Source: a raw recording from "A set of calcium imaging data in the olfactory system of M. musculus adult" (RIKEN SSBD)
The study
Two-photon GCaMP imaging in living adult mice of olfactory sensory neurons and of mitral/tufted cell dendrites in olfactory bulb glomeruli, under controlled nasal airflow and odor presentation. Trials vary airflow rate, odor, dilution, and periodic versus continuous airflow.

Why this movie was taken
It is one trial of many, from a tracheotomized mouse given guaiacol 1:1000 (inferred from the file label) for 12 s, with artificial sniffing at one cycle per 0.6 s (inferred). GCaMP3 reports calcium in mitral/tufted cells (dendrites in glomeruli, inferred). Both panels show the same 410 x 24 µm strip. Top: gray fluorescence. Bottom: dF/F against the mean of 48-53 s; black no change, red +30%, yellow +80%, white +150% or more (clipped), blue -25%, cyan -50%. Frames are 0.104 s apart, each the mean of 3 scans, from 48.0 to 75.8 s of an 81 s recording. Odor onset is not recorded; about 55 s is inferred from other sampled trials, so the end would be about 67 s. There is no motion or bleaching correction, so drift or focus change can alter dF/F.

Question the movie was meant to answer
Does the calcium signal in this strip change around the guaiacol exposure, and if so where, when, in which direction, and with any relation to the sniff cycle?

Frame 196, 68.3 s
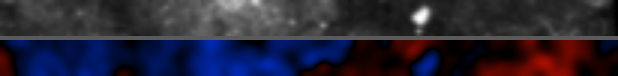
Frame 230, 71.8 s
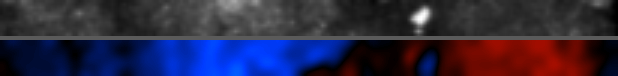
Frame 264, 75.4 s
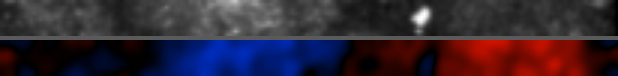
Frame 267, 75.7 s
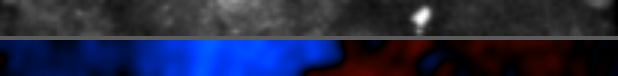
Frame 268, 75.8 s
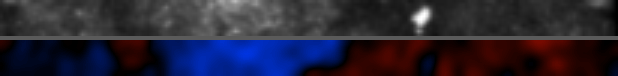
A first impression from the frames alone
The strong glomerulus gains a regular airflow rhythm after odor that it lacked before. Seen: after reaching about 6-7% at 68.5-69.1 s it ripples every 0.6 s, cresting near 12-20% and falling to about 0-7%, until the end. Before odor it gave only occasional events. Some 8 s exceeds plausible GCaMP3 decay, and a decaying indicator would not ripple. Inference: residual guaiacol is sampled by each sniff, or prior odor raised the reliability of a weak airflow response. Crests do not clearly decay over about 5 s, whereas simple washout should weaken them. The low resting signal inflates percentages.

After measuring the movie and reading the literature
Smell leaves a glomerulus pulsing with each sniff
In one recording, the brain spot that responded most strongly to a 12-second smell fell almost to rest and then pulsed with every artificial sniff, more strongly and regularly than in the seven seconds before the smell; leftover odor or a changed response to plain air could each explain it.

The tests that would decide the cause could not be run: an odor detector at the nose, a blank trial, repeat trials, and the unseen first 48 s. What follows is one glomerulus in one trial.

Three glomeruli are visible. Before odor the middle one follows each artificial sniff, while the right one gives small irregular events. During guaiacol the right one responds most strongly, more than fourfold above its resting signal.

The pixels bear the observation out. From 70.4 s, 9 of 9 cycles swing by 29-38% of resting signal, each above the largest of the 11 pre-odor cycles (28.5%, mean 14%). The frequency is that of the sniff, and the rhythm explains 88% of detrended variance. Swings are 8-15% at 68-69 s, reach 33-38% by 70.4-71 s, then hold to the end. The rhythm was not new: weak locking existed before odor, and persisted in the small swings just after it. The gain is two- to threefold, seen in 8 of 8 tiles.

Processing is unlikely to have produced it. Shifting the image up to a pixel changes this region by under 0.5%. The rhythm is absent from the gap and bright body in comparable size, and the neighbour's own rhythm halves. The dF/F uses one fixed baseline for all times. Three-scan averaging leaves nearly six samples per cycle. Excerpting is the real weakness: only 7 s of baseline are shown, and the strong rhythm might have occurred earlier.

Mechanism is inferred. The ordinary account is residual guaiacol drawn in at each sniff; the nearest paper I opened (PMC6597857) explains small post-odor transients so. Simple washout would shrink, not grow, but recovery from adaptation or suppression could offset it; both other glomeruli are below rest then. The left glomerulus, also odor-driven, shows no excess, which counts weakly against residue. Lag behind the middle glomerulus is 106 ms before, 15 ms in late odor and 62 ms after, and does not decide.

A raised gain of a true airflow response fits the growth, plateau and opposite change next door. Airflow responses are known (PMC13116878), as are long post-odor states (PMC13066794). What remains as new is the growing, sustained sniff rhythm. The probable source paper could not be read. I favour residual odor with recovery (about 50%) over changed gain (about 30%), with unrelated drift at about 16%.

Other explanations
(1) Changed gain of a real airflow response, by prior activity or by release from inhibition as the middle glomerulus weakens, about 30%. For: weak locked events before odor; growth and plateau; opposite change next door; post lag interval (53-73 ms) overlaps marginally the wide pre interval (70-161 ms). Against: post lag point estimate lies between odor and pre; pre events may themselves be traces from earlier trials; odor-free air is not shown.
(2) Unrelated slow change in state, airflow or baseline, about 16%. For: one trial, 7 s of baseline, 48 s of earlier recording unseen, so the strong rhythm might have been present earlier; left and middle rhythms also creep up late. Against: neighbours change in opposite directions, timed to odor end.
(3) Motion, focus, scatter, sampling or display artefact, about 4%. Against: shift test, flat gap and body, absolute amplitudes.
(4) Indicator decay alone cannot make a rhythm; it may explain the trough falling from about 16% to 7%.

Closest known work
Nearest: PMC6597857 (passages opened). Same: artificial inhalation, two-photon imaging, inhalation-linked transients after odor, attributed to incomplete clearance. Differs: small and immediate, at 0.25 Hz. Left as new: a rhythm that first shrinks, grows over about 2-3 s and holds, in one glomerulus.
PMC13066794 (passages opened): mouse mitral/tufted glomeruli carry odor-specific activity through a 55 s interval; ON and OFF patterns anticorrelated. Same: long post-odor change. Differs: awake, not sniff-resolved in the passages read; here the most driven glomerulus is raised.
PMC4585128 (passages opened): 30 s odor lowers later odor responses for minutes; opposite sign, tests odor rather than air.
PMC13116878 (passages opened): basal glomerular activity partly airflow-driven; cites airflow responses in about 50% (axons) and 80% (mitral) of glomeruli. No odor-induced gain in the passages read.
PMC7378796 (passages opened): sniff-locking and brain state; no post-odor change found.
PMC4219419 (opened, no matching passage).

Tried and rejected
In-plane motion, scattered light, repeated frames and decay alone do not explain the rhythm. 'No rhythm before odor' rejected. My earlier 'almost rhythm-free for two seconds' rejected: small locked swings were present. Lag cannot separate airflow from odor: the intervals overlap marginally. Could not run: odor detector, blank trial, unseen 0-48 s, repeat trials, z focus. Ten searches found no report of a growing post-odor sniff rhythm; they cover open papers only.

